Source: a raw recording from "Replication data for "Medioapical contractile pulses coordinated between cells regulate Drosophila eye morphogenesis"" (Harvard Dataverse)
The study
The authors film the apical surface of the retina in intact Drosophila pupae, through the opened pupal case, during lattice remodelling. Each ommatidium has four central cone cells and two primary pigment cells, framed by secondary (edge) and tertiary (corner) lattice cells and bristles. The collection covers F-actin and myosin II in wild type, laser ablation of the medioapical network (mid-apical face, not junctions), and Rho1-overexpressing eyes with F-actin, active-Rho1 or RhoGAP71E reporters.

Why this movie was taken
It is one eye from the Rho1-overexpression set. Grey is RhoGAP71E-GFP, a tagged Rho1-inactivating protein; signal is weak and grainy. There is one channel and one panel, 147 frames about 6.2 s apart, 0 to about 15.0 min, 0.085 µm per pixel. No stimulus during recording is listed; pupal age and induction time are not in the file. Each frame is one plane, probably a thin apical projection, smoothed here. Black borders probably come from drift correction; overall brightness can change with bleaching or focus. The deposit has no unperturbed control for this reporter, and brightness is not comparable between movies.

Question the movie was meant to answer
When Rho1 is overexpressed, where is RhoGAP71E-GFP at the apical surface, and does its level or distribution in lattice cells change over time?

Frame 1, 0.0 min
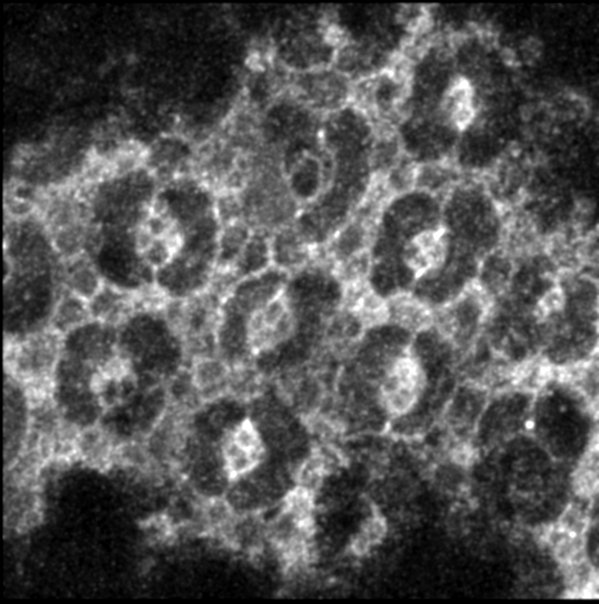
The pupal fly retina is tiling its apical surface into ommatidia, each with cone cells enclosed by two primary pigment cells and framed by shared lattice cells and bristles. Normally, lattice cells settle into a hexagonal frame as Rho1 drives pulses of actomyosin on the medioapical face and along junctions. Contraction has to be released as well as generated, and RhoGAPs do this by speeding GTP hydrolysis on Rho1. In the fly mesoderm, RhoGAP71E (also called C-GAP) ends each Rho1-driven myosin pulse [PMC7054018]. With Rho1 in excess, the question is where this GAP sits and whether its level pulses or shifts in lattice cells.

At the start, RhoGAP71E-GFP is strongest in most cone-cell clusters, with bright spots where the two primary cells meet at the cluster poles. It is low across the broad primary-cell apices and intermediate, grainy and uneven in the lattice, both over cell faces and along some borders. Two ommatidia differ: the upper-centre one shows a GAP-lined ring around a dim cone face, and at the lower-right edge two primary-like cells meet at a bright spot beside a dim, rounded region about 4 µm across, possibly a cone cluster not sampled at its apex. Small, rounded lattice cells crowd together in place of single edge cells. Excess Rho1 may contribute, but the normal retina also holds surplus lattice cells until programmed death removes them [PMC1950886], and there is no control here. The dark margins probably reflect the eye curving out of the focal plane. One frame cannot show GAP dynamics.

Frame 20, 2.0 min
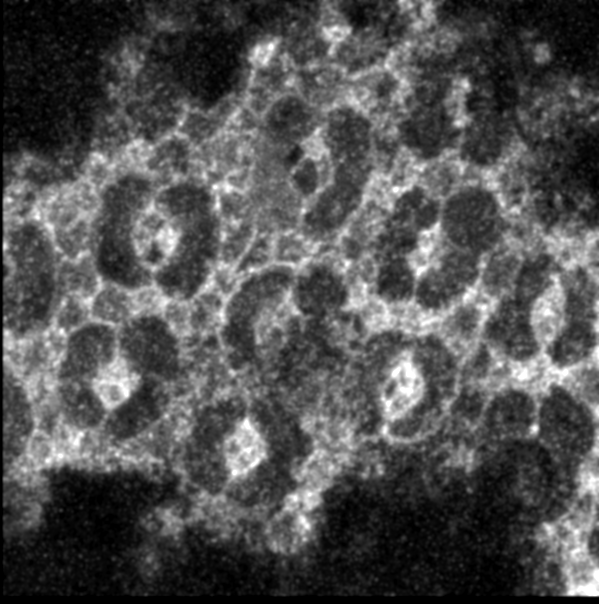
RhoGAP71E keeps its cell-type pattern over these two minutes, high in most cone-cell clusters, low across primary-cell apices and intermediate in the lattice, but individual cone pools already move in opposite directions. The top-right cluster loses nearly half its signal. The lower-left cluster brightens by about half as its partly dim faces fill, and the right-edge cluster grows brighter and sharper. The signal in their primary cells changes much less, so cone cells seem to hold a pool that varies on its own, although whether it is active against Rho1 cannot be read from GFP.

Focus is part of the story in places. In the central ommatidium the cone cluster fades slightly while the outline of one of its primary cells blurs, which suits an undulating apical surface moving through the focal plane. The lower-left cluster, by contrast, fills beside primary cells that stay recognisable, so its cone apices have risen relative to them or have recruited GAP. The bright spot where two primary-like cells meet at the lower-right edge dims gradually but is still visible at 2.0 min.

Lattice cells keep their crowded arrangement, and the grainy signal on their faces and borders varies without a clear pulse, so brief release of contraction is neither shown nor excluded.

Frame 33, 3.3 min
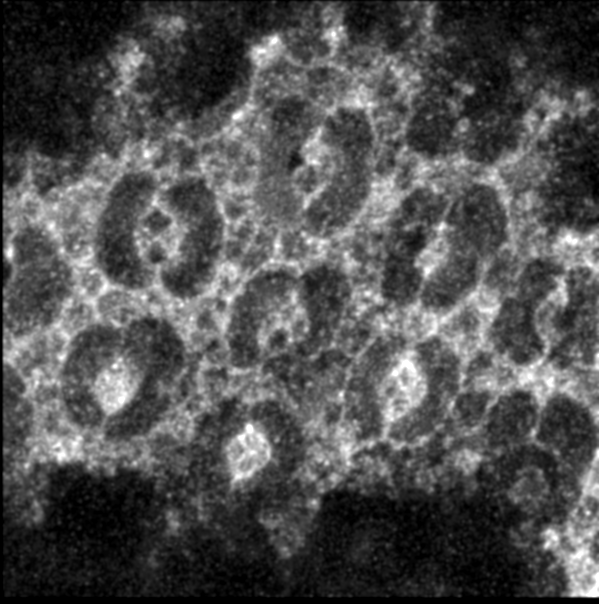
RhoGAP71E stays concentrated in cone cells, but the pools keep changing cluster by cluster. The lowest complete cluster keeps bright cone-cell borders and spots at its poles throughout, arguing for a stable junctional pool there. By contrast, the cluster at the upper left loses part of its bright central patch and shows two darker cone-cell faces. The right-edge cluster is bright until about 2.6 min, then loses nearly half its signal over the next 40 seconds as a dark gap opens beside it, and the top-right cluster continues its steady fade. These losses take tens of seconds to minutes, slow enough for either GAP turnover or a sinking apex.

The central ommatidium, which had been blurring, partly regains its primary-cell outline and cone borders, so focus explains that change better than lasting GAP loss. Several lobed primary cells now look like smoother crescents, probably because a different level of their domed apices is sampled, although real relaxation is possible.

Lattice cells remain crowded, with intermediate, grainy GAP. Patches between the lower ommatidia brighten and fade irregularly as borders come and go. A patch beside the upper-right ommatidium brightens between about 2.1 and 3.1 min, a rise too slow and too isolated to be called a pulse.

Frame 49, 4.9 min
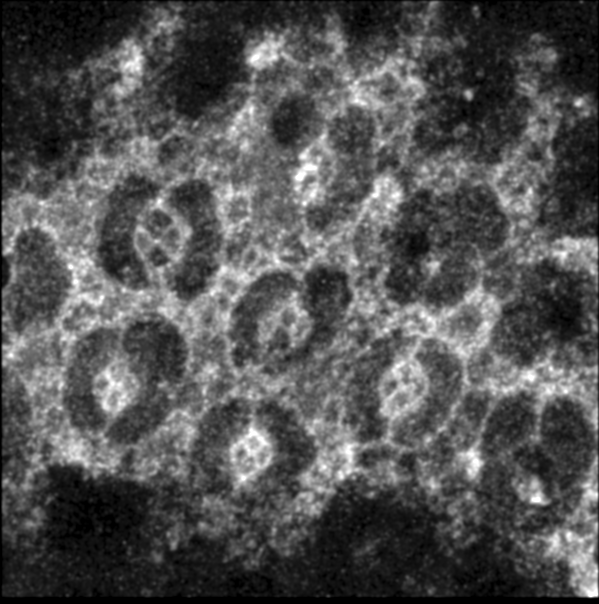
RhoGAP71E separates into two pools in the cone cells, a persistent one along their borders and a variable one over their faces. In the upper-left cluster the right-hand face loses about a third of its signal and the upper one also dims, while the borders stay bright, so by 4.9 min all four faces stand out. The primary cells on either side hold their level, so the medioapical GAP has thinned or the cone apices have dropped below the imaged plane. The lower-left and right-of-centre clusters also show dimmer faces between bright borders, and the lowest keeps its outlined faces. The upper-centre cluster does the reverse, its dim ring filling into a bright patch.

Toward the opposite side, the right-edge cluster gives way to a hole nearly as dark as the tissue-free margin by about 4.2 min. The neighbouring upper-right cluster fades more gradually, as the upper outlines of its primary cells blur. In the lower-right-edge ommatidium, a new bright patch forms within the dim round region and roughly doubles in signal, evidence for a cone cluster there. Local rises and falls of cone apices fit this better than one tilt of the whole surface, although GAP recruitment and loss would look similar.

Among the crowded lattice cells, a small patch near the lower-right-edge ommatidium brightens mainly between about 3.1 and 4.1 min. It could be local GAP accumulation, perhaps in response to active Rho1, while the patch beside the upper-right ommatidium simply holds.

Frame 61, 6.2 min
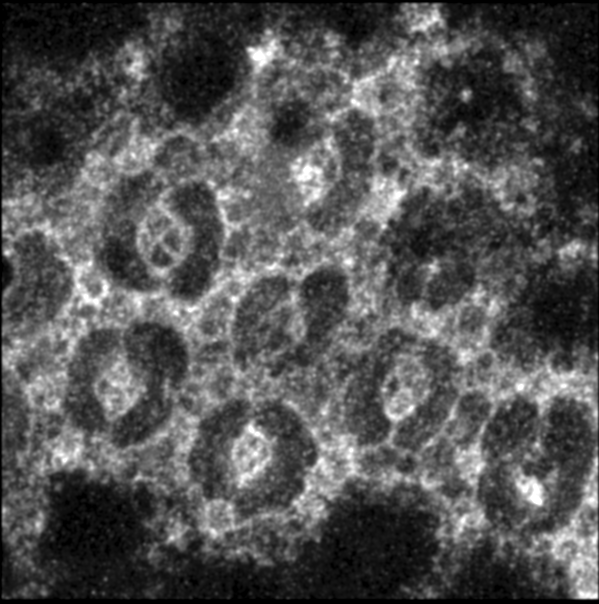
RhoGAP71E still shows no lattice-wide rise or fall, but some local pools persist. The bright lattice patch beside the fading upper-right ommatidium keeps its GAP signal throughout, so it looks more like a sustained accumulation than a brief pulse, perhaps where Rho1 activity is high, although this reporter cannot show that. Below the same ommatidium, a lattice cell carries a GAP-rich rim around a dimmer face. The rim weakens slowly through the interval, by about a seventh, while the face keeps its level, which hints at a thinning junctional pool, although nearby large-cell outlines blur too.

In the lower-right-edge ommatidium, the new cone patch brightens steadily, by nearly half, while the lower outlines of its primary cells become clearer. It lies about 5 µm from the spot where those two cells met at the start, so it is a different structure and not a recovery of that spot. Clearer outlines suggest that this side of the tissue is also moving into focus.

The upper-right cluster reaches its lowest level near 6 min, leaving only a small bright point at its lower pole and a gap as dark as the margins. The central cone cluster fades again. The upper-left cluster keeps its GAP-lined borders around four dim faces, as a stable junctional pool would, and its upper face just begins to refill.

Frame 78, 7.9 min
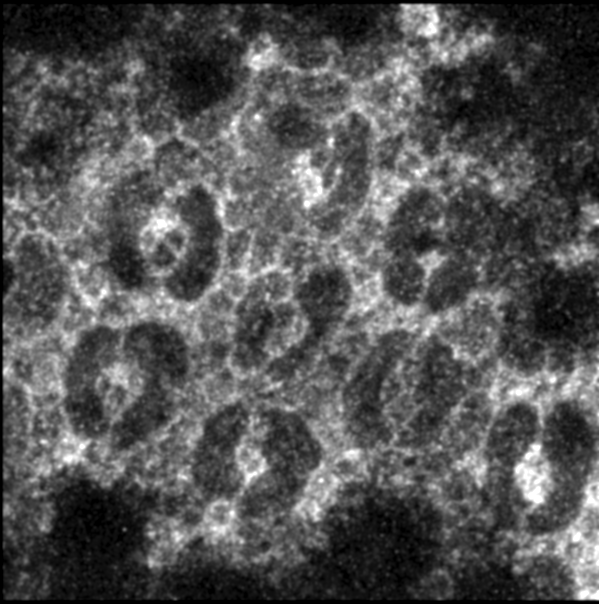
RhoGAP71E refills one cone-cell face of the upper-left cluster while its neighbours stay dim. The upper face rises more than twofold to become bright, whereas the right-hand and lower faces remain dark between GAP-lined borders. The primary cell beside them keeps its low signal. Neighbouring cone cells in one cluster can therefore behave independently, as expected for cell-by-cell GAP recruitment or cell-by-cell rise of the apex, and a uniform focus shift does not explain it well.

Neighbouring ommatidia diverge again. Right of centre, the cone cluster continues a gradual decline and loses its last bright patches by about 7.5 min, leaving dim, grainy faces and thin GAP-lined borders. The central cluster reaches its lowest level near 7.2 min. At the lower-right edge, the cone patch lengthens toward the pole where the two primary cells meet, and becomes an elongated, very bright GAP-rich cluster, confirming an ordinary arrangement of cone cells between two primary cells. The upper-right ommatidium's large-cell outlines sharpen into several lobes around a small returning bright point.

The lattice cell with a rimmed, dim face evens out because its rim loses signal while the centre does not rise. That argues against a transfer of GAP from junction to medioapical face, although its outline also changed. There is again no lattice-wide rise or fall.

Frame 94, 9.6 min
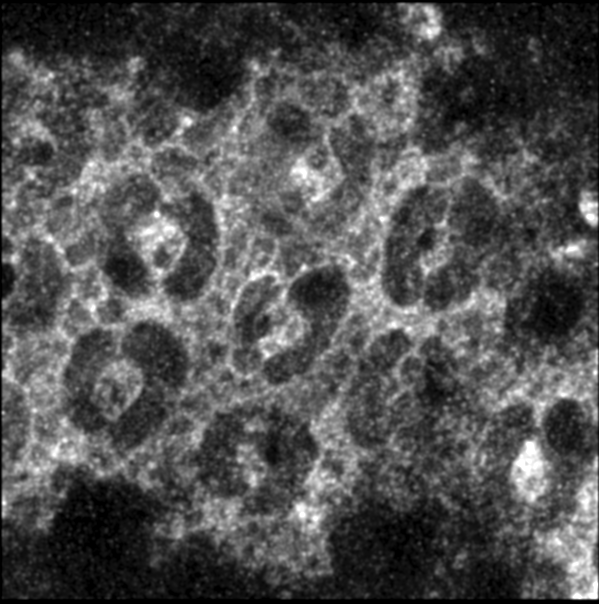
RhoGAP71E continues to rise and fall in separate cone clusters. The right-of-centre ommatidium, now dim, still shows small rounded cone-cell faces separated by thin GAP-lined borders. These borders are clear near 8.6 to 8.9 min, then the lower half dissolves into grain while an upper pair of faces stays outlined. A junctional pool therefore outlasts the bright patches, although blurring of the surrounding outlines shows that focus also changes here. A gap opens beside this cluster and darkens.

The lowest cluster, stable until now, loses about a third of its signal, and a dark hole appears beside it by about 8.6 min. Its primary-cell borders blur partly, so height and GAP level are hard to separate. In the opposite direction, the central cluster regains its bright patch and crisp primary-cell outlines, and the upper-left cluster's right-hand face begins to fill after its upper one. The upper-right cluster partly returns as a GAP-lined cone face beside a dark hole, and two left-hand lobes there join into one smooth crescent, so they were probably parts of a single primary cell. The lower-right-edge cluster stays bright throughout.

The crowded lattice shows no shared pulse. A GAP-rich patch beside the lowest ommatidium lasts throughout, though its shape varies, which suggests a sustained local pool. The formerly rimmed lattice cell regains part of its rim signal but can no longer be cleanly delimited.

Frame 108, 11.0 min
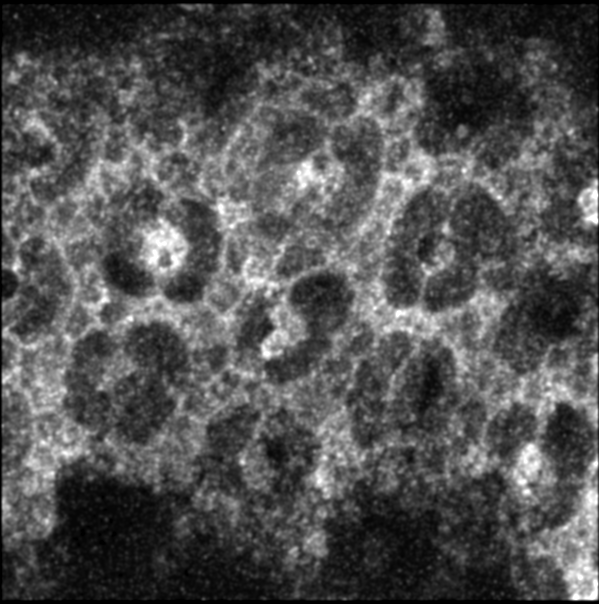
RhoGAP71E's cone-cell pools again diverge between ommatidia. In the lower-left cluster, the GAP-lined ring blurs by 9.8 min and then fades until the cone region is nearly as dim as its primary cells. Those primary cells keep their signal and stay recognisable, so a simple loss of focus across the whole ommatidium explains this less well. The cone apices may sit at a different height, but genuine local GAP loss is possible. The lowest cluster also stays dim beside a hole as dark as the tissue margin, as if part of the apical surface had sunk below the imaged plane.

The upper-left cluster fills further. Its right-hand face brightens after the upper one, the lower face follows, and by the end only a small dim face remains in the bright patch. The central cluster's signal becomes strongest at its lower end. In the right-of-centre ommatidium, the small rounded faces are no longer resolved, and a thin GAP-rich seam remains between its primary cells, beside a widening dark gap.

The lattice patch beside the lowest ommatidium persists as an elongated, grainy band while its brightest lower spot weakens. This supports a sustained pool spanning several crowded cells, perhaps with local turnover, but gives no evidence of a coordinated lattice pulse.

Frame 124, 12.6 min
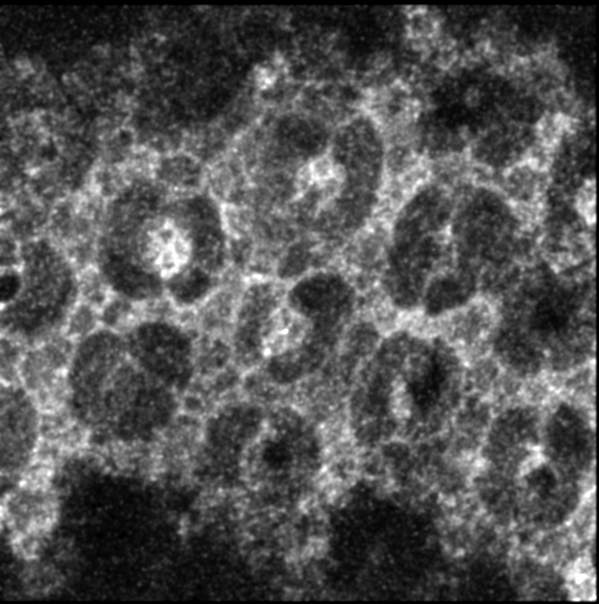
RhoGAP71E reappears between the primary cells of the right-of-centre ommatidium. The thin seam seen there at 11.0 min gives way by about 11.8 min to an elongated, GAP-rich patch that then persists, while the neighbouring large-cell outlines sharpen. A dark gap remains beside it, in the place where the rest of the cluster or its primary cell should lie. This favours part of the cone cluster re-entering the imaged plane, although local recruitment is possible.

The lower-right-edge ommatidium does the reverse. Its compact bright cluster narrows into a hooked border, and a dim face opens beside it from about 11.8 min, reaching roughly 2.5 to 3 µm² by the end. The hook is probably a junctional pool bounding a cone apex that has emptied of GAP or sunk from the plane. The upper-left cluster completes its sequence as the lower face fills last, which makes the whole cluster bright. The lower-left cone region stays dim, with thin seams between lobes, so local GAP loss remains possible there, and the upper-right cluster fades for a second time.

Crowded lattice cells keep an intermediate, uneven signal. A small patch beside the lower-right-edge ommatidium, at the site of the one seen near 4 to 6 min, has brightened again and holds for over a minute, so this pool waxes and wanes over several minutes. The patch beside the lowest ommatidium becomes less distinct. There is still no shared lattice pulse.

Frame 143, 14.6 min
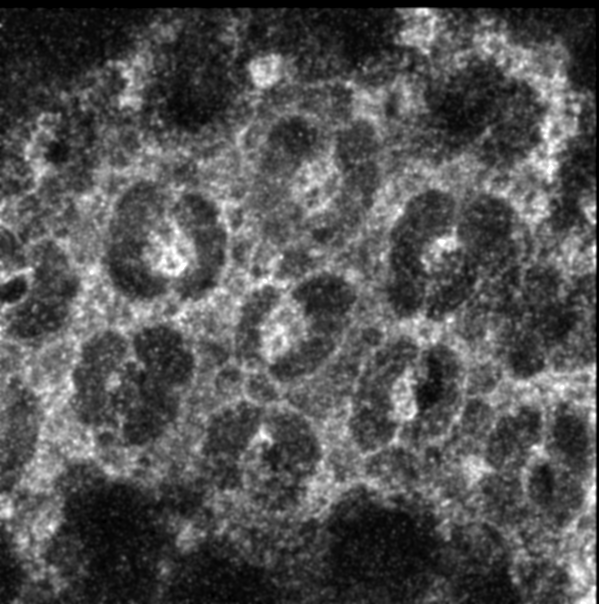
RhoGAP71E returns to the centre of the upper-right ommatidium, whose cone signal had been lost by about 5 to 6 min, partly returned near 9 to 10 min and faded again. A small spot on the seam between its primary cells brightens from about 13.3 min, then spreads into an elongated patch. The primary-cell outlines stay recognisable, although the lower one grows blurrier, so a focus shift of the whole ommatidium is not enough. The cone apices probably rise relative to their primary cells, perhaps as contractile tension changes, although local GAP recruitment would look similar. Right of centre, the elongated cone patch also keeps brightening while the dark gap beside it shrinks a little.

In the lower-right-edge ommatidium, the hooked border becomes a thin GAP-lined rim around an elongated dim face, which widens to nearly 5 µm² by about 14 min and then starts to narrow. This strengthens the case for a junctional pool there. The upper-left cluster stays bright overall, while its upper and left-hand faces begin to dim again.

Crowded lattice cells stay intermediate overall. A GAP-rich band at the tissue edge beside the top-right ommatidium brightens through most of the interval, at least partly because that edge is coming into view. Near the end of the recording, lattice GAP still looks patchy and locally sustained, with no shared pulse or steady trend.

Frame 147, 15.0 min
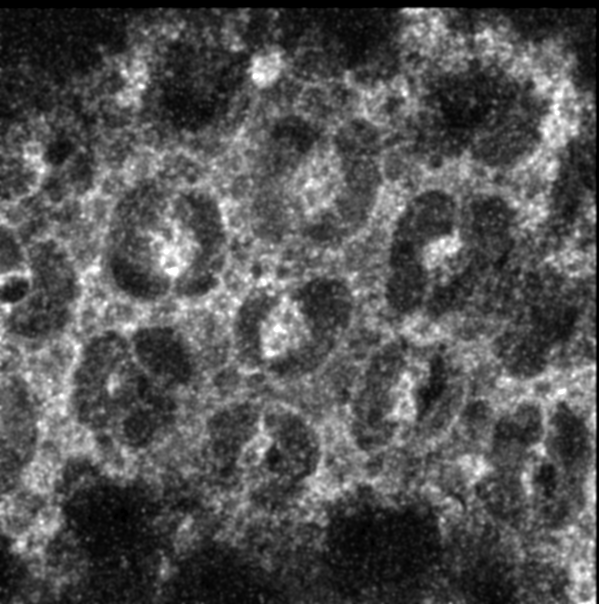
RhoGAP71E holds its cell-type pattern over these last 25 seconds, with no lattice-wide rise or fall. The upper-right ommatidium keeps the cone pool that had just returned, as a compact patch between still recognisable primary cells. It is therefore more than momentary flicker, though a change in cone-cell height and local recruitment remain hard to separate. The right-of-centre patch also persists while the dark gap beside it narrows slightly.

The lower-right-edge ommatidium keeps a GAP-lined border along one side of its dim face. The rest of that rim and the small lattice-cell rims change only within the grain of single frames, so they are not evidence of GAP building up or leaving junctions. The band beside the top-right ommatidium persists.

Across the recording, RhoGAP71E is high in most cone clusters, low in primary cells and patchy in the disordered lattice. Cone pools rise and fall over minutes, one cluster and sometimes one cell at a time. Some lattice pools last for minutes and vary locally, but no shared or regular pulse is resolved, and without a control none of this can be assigned to excess Rho1.

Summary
Retinal cells shape their apices with Rho1-driven actomyosin contraction, and RhoGAPs can limit it by speeding GTP hydrolysis on Rho1. Throughout, RhoGAP71E is high in most visible cone clusters, low in primary cells, and intermediate and patchy across a crowded, disordered lattice.

The clearest dynamics are in cone cells, whose pools change two- to threefold over minutes, without synchrony, while the signal in neighbouring primary cells changes far less. The upper-left cluster empties to four dim faces with GAP-rich borders by 4.9 min, then refills face by face, upper first, then right, then lower, and is bright by about 12 min. The upper-centre cluster fills over the first 5 min. The top-right and right-edge clusters are lost by about 4 min. The upper-right cluster is lost by 5 to 6 min, partly returns near 10 min, fades, and returns after 13 min. The right-of-centre cluster declines gradually from about 4 to 8 min and regains an elongated patch from about 11.8 min. The lower-right-edge cluster emerges after 3 min, is brightest near 7 to 8 min, then becomes a rim around a dim face. The lower-left and lowest clusters fade between about 5 and 11 min. Apical height changes, GAP turnover, or both could produce this.

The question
The movie answers this partly. Location is fairly clear: RhoGAP71E is enriched in cone cells, with a persistent component along their borders and a variable one over their faces, and is low in primary apices. In the lattice it occupies both cell faces and borders, but grain and blurred outlines prevent a reliable split between medioapical and junctional pools.

In the lattice there is no shared rise, fall or pulse. Small lattice regions do fluctuate: neighbouring sites agree only over a few micrometres, and a local level persists for about two minutes before it is forgotten. A regular two-minute pulse of about 5% running in most lattice cells should have been detected, and none was. Occasional pulses in single cells, or irregular ones, could be missed, and cell movement and height add to the fluctuations. Image grain increases while mean brightness stays level, so the brightness was probably rescaled for bleaching, which could hide a slow lattice-wide fall. Without a control no pattern can be attributed to excess Rho1.

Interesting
1. Cone cells within one cluster empty and fill separately (upper left, 3 to 14 min), with little change in local sharpness around them. Cone apices may move relative to primary cells, or GAP may be recruited cell by cell. In the fly mesoderm this GAP ends each Rho1-driven pulse [PMC7054018], so slow Rho1 cycles in cone cells are one possible cause. A second Rho1-overexpressing eye filmed the same way also shows cone faces darkening and refilling over minutes. The change is clear and its cause uncertain. Fast z-stacks with a membrane marker and an active-Rho1 sensor would separate these, and photobleaching recovery would measure turnover.

2. Holes nearly as dark as the tissue-free margin open beside or within several cone clusters, for example right of centre from about 9.6 min. Darker than primary cytoplasm, they probably mark apical surface that has sunk below the imaged plane, which favours height change there. Confidence is moderate. A membrane marker in z-stacks would test it.

3. A compact patch in the upper lattice is bright for about 8 min, fades between about 9 and 11 min, and returns at the same site by about 13 min. It could be a bristle-group cell or a long-lived GAP pool passing in and out of view. Bristle and junction markers would identify it.

4. In the upper-centre ommatidium, the broad area beside the cone cluster, probably one primary cell, stays about a third brighter than the primary cell opposite for nearly the whole recording. Sister cells may differ in GAP or Rho1 expression, or in height. Confidence is moderate. Volumetric imaging with a cytoplasmic reference and marked Rho1 clones would help.

